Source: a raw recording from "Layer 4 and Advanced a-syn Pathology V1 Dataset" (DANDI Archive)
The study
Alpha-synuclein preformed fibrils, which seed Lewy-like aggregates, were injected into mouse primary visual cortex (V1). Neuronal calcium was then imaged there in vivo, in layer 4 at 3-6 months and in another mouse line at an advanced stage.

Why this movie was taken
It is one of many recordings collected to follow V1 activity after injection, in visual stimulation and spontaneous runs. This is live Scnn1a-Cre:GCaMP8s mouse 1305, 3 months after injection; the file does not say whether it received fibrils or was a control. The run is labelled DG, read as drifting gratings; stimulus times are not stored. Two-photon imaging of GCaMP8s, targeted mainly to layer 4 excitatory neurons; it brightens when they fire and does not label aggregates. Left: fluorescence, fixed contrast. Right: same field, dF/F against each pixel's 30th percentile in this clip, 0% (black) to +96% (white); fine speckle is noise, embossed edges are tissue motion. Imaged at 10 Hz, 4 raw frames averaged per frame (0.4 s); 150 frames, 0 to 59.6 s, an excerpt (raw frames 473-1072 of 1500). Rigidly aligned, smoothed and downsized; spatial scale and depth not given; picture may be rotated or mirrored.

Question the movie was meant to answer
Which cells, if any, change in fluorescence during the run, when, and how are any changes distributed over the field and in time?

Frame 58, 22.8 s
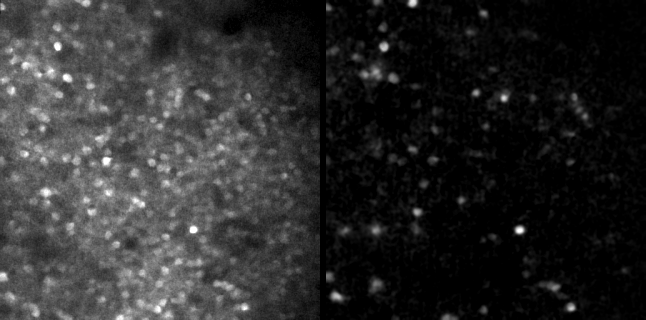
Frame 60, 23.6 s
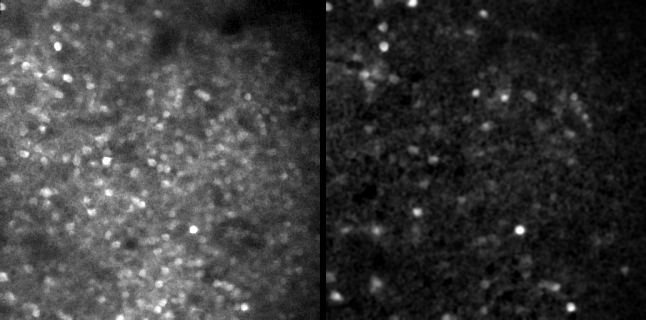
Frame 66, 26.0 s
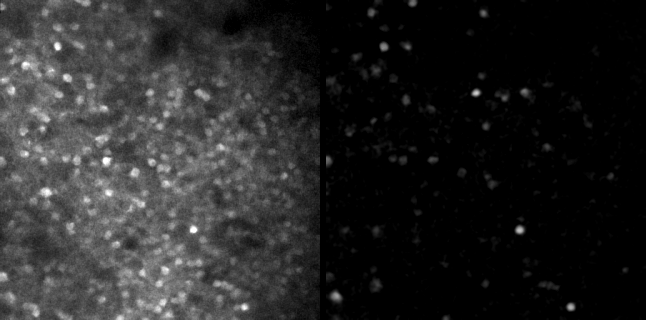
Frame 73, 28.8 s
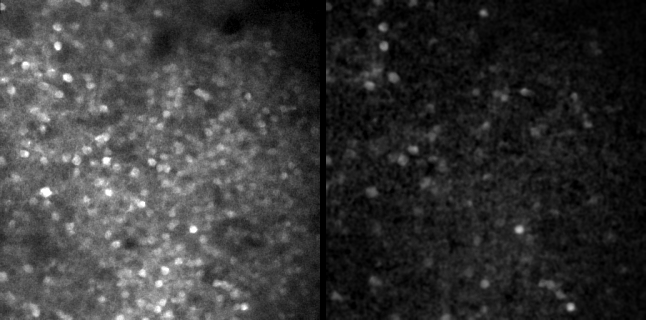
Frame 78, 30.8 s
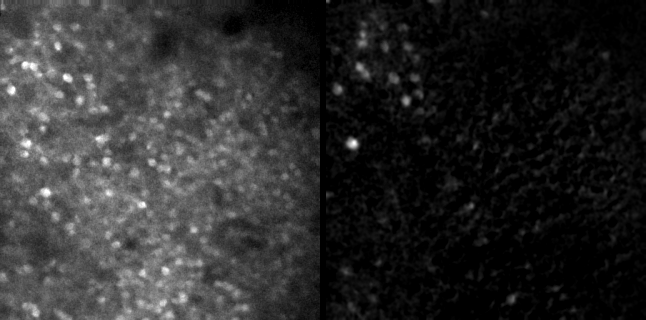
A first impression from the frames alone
Near-complete exchange of the active layer 4 ensemble within about 1.5 s. Seen: between 28.8 and 30.4 s most active neurons fall toward baseline, including the lower-middle cell after about 10 s of signal, while another set rises. The notes measured a fall from 31% to 9% above surroundings in fifteen cells and a rise from near 0 to 36% in nine. Elsewhere in the clip turnover is mostly cell by cell. Known: a new grating direction, arousal or locomotion can each re-select V1 neurons. Inference: one common cause. Motion at 29.2 and 30.8 s is a serious confound, but the sharp resting anatomy on both sides and the cell-specific rises argue against focus alone.

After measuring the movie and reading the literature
Layer 4 cells swap, perhaps between grating trials
At about 29-30 s, 18 of 24 lit-up visual cortex neurons fade and 7 others briefly brighten; the change is real and in this movie follows a 4-second, probably stimulus-driven rhythm, but equally complete changes occur in other runs, including runs without stimulation.

The first reader saw most active layer 4 neurons fade between 28.8 and 30.4 s while others brightened. I re-measured this on the linearised fluorescence panel with piecewise motion correction and neuropil subtraction. The decisive test, alignment to stimulus, wheel or pupil logs, cannot be run.

The turnover is real. Of 24 cells on at frames 72-73, 18 lost more than half their signal and seven new cells came on. The pattern before and after correlates 0.03, the lowest in the clip, registered or not. Focus does not explain it: frames 73-78 match the template, anatomy outside active cells is stable, and only 4 of 176 inactive cells changed appreciably. The same tests detect blurred frames 131-132. Averaging limits timing to 0.4 s but cannot create opposite changes; baseline choice does alter completeness, from 25 of 42 to 6 of 8 on cells lost.

The description needs correcting. A larger loss came earlier, at 25-27 s, when cells on fell from 50 to 7. A weaker burst of the same pattern then ended at 29-30 s. The seven newcomers were brief, and the next lasting pattern began near 33 s. Comparable turnover occurs at frames 103-107: 13 of 16 cells faded and eight came on.

Why then? Mean activity carries a 4.0 s rhythm in three of four grating runs, in two mice, at nearly the same phase of run time, and in neither of two spontaneous runs. In this movie pattern changes follow it too, and the switch is the falling side of a peak. Direction-selective neurons would behave so when one grating ends and a different one follows; that is inference.

Several measurements go against it. Pattern changes do not lock to 4 s in the other two rhythmic runs, and a fourth grating run has no rhythm. Both spontaneous runs contain comparable switches, down to -0.08, and pseudo-trial drops to -0.19. A 12 s block structure is not significant. I therefore give the stimulus account about 60% and a state change about 33%.

The nearest paper opened, PMC11015011, reports grating-driven V1 ensembles that combine activation with inactivation in layer 2/3. PMC7092962 reports that nearly all layer 4 neurons respond to gratings, with orientation and direction selectivity. PMC8376248 reports ensembles in spontaneous activity too. What remains is one layer 4 example without stimulus times. Injection status is unknown, so nothing links it to alpha-synuclein. The finding is real but ordinary.

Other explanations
1) Spontaneous or arousal/locomotion-driven change that happens to fall at this phase. About 33%. For: both spontaneous runs contain comparable switches (r=0.20, -0.08); jitter rises to about 0.6 px at frame 74 and stays somewhat raised. Against: in this movie pattern changes are 4 s locked. No wheel or pupil data. A mixture is possible. The spontaneous runs are at 6 months, this run at 3, so they are not matched controls.
2) Focus or tissue motion exposing different cells. About 4%. For: embossed frames 74 and 78. Against: normal template correlation and anatomy, quiet inactive cells, same r unregistered.
3) Display, averaging, baseline or excerpt artefact. About 2% for the turnover itself. Measured on the linearised left panel; 0.1% of pixels saturated. The picture is one plane, not a projection. Averaging 4 raw frames limits timing to 0.4 s and cannot create opposite changes in different cells. The 60 s excerpt and percentile baseline do set how complete it looks.
4) Fibril-related instability. About 1%, not testable: injection status unknown.

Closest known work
Nearest: PMC11015011 (opened, passages): V1 layer 2/3 in awake mice, drifting gratings; ensembles of coactive neurons with simultaneous inactivation of others, orientation-selective. Same: specific neurons gained and lost together. Differs: layer 2/3, known stimulus times, no alpha-synuclein. Left as new: only a layer 4 example in this dataset, without stimulus times.
PMC7092962 (opened, passages): about 90% of layer 4 V1 neurons respond to gratings, with orientation/direction selectivity. Same layer and stimulus type. Differs: tuning at about 0.8 Hz, no switch dynamics.
PMC8376248 (opened, passages): V1 layer 2/3 ensembles in spontaneous and evoked activity. Differs: stability over weeks.
PMC5030095 (abstract only): locomotion affects layer 2/3 and 4 cell types in V1; bears on rival 1.
PMC8643497 (search abstract plus reference-list passages only): alpha-synuclein seeding model; no match in what was read.

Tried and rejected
- Z-shift or motion as cause: rejected; the same measures detect blurred frames 131-132.
- Neuropil or registration artefact: r stays near 0 without either. Baseline choice moves r from 0.19 to -0.18.
- Uniqueness of the event: rejected.
- Stimulus order across the two grating runs of this mouse: fields do not match (cross-correlation 0.076), not testable.
- 12 s block structure: not significant. Recurrence of a pattern at a longer lag: not seen.
- 4 s locking of pattern changes as a general feature of grating runs: failed in the other three.
- Rhythm p values use a smoothed-spectrum null, uncorrected; 4 s was chosen after seeing the traces.

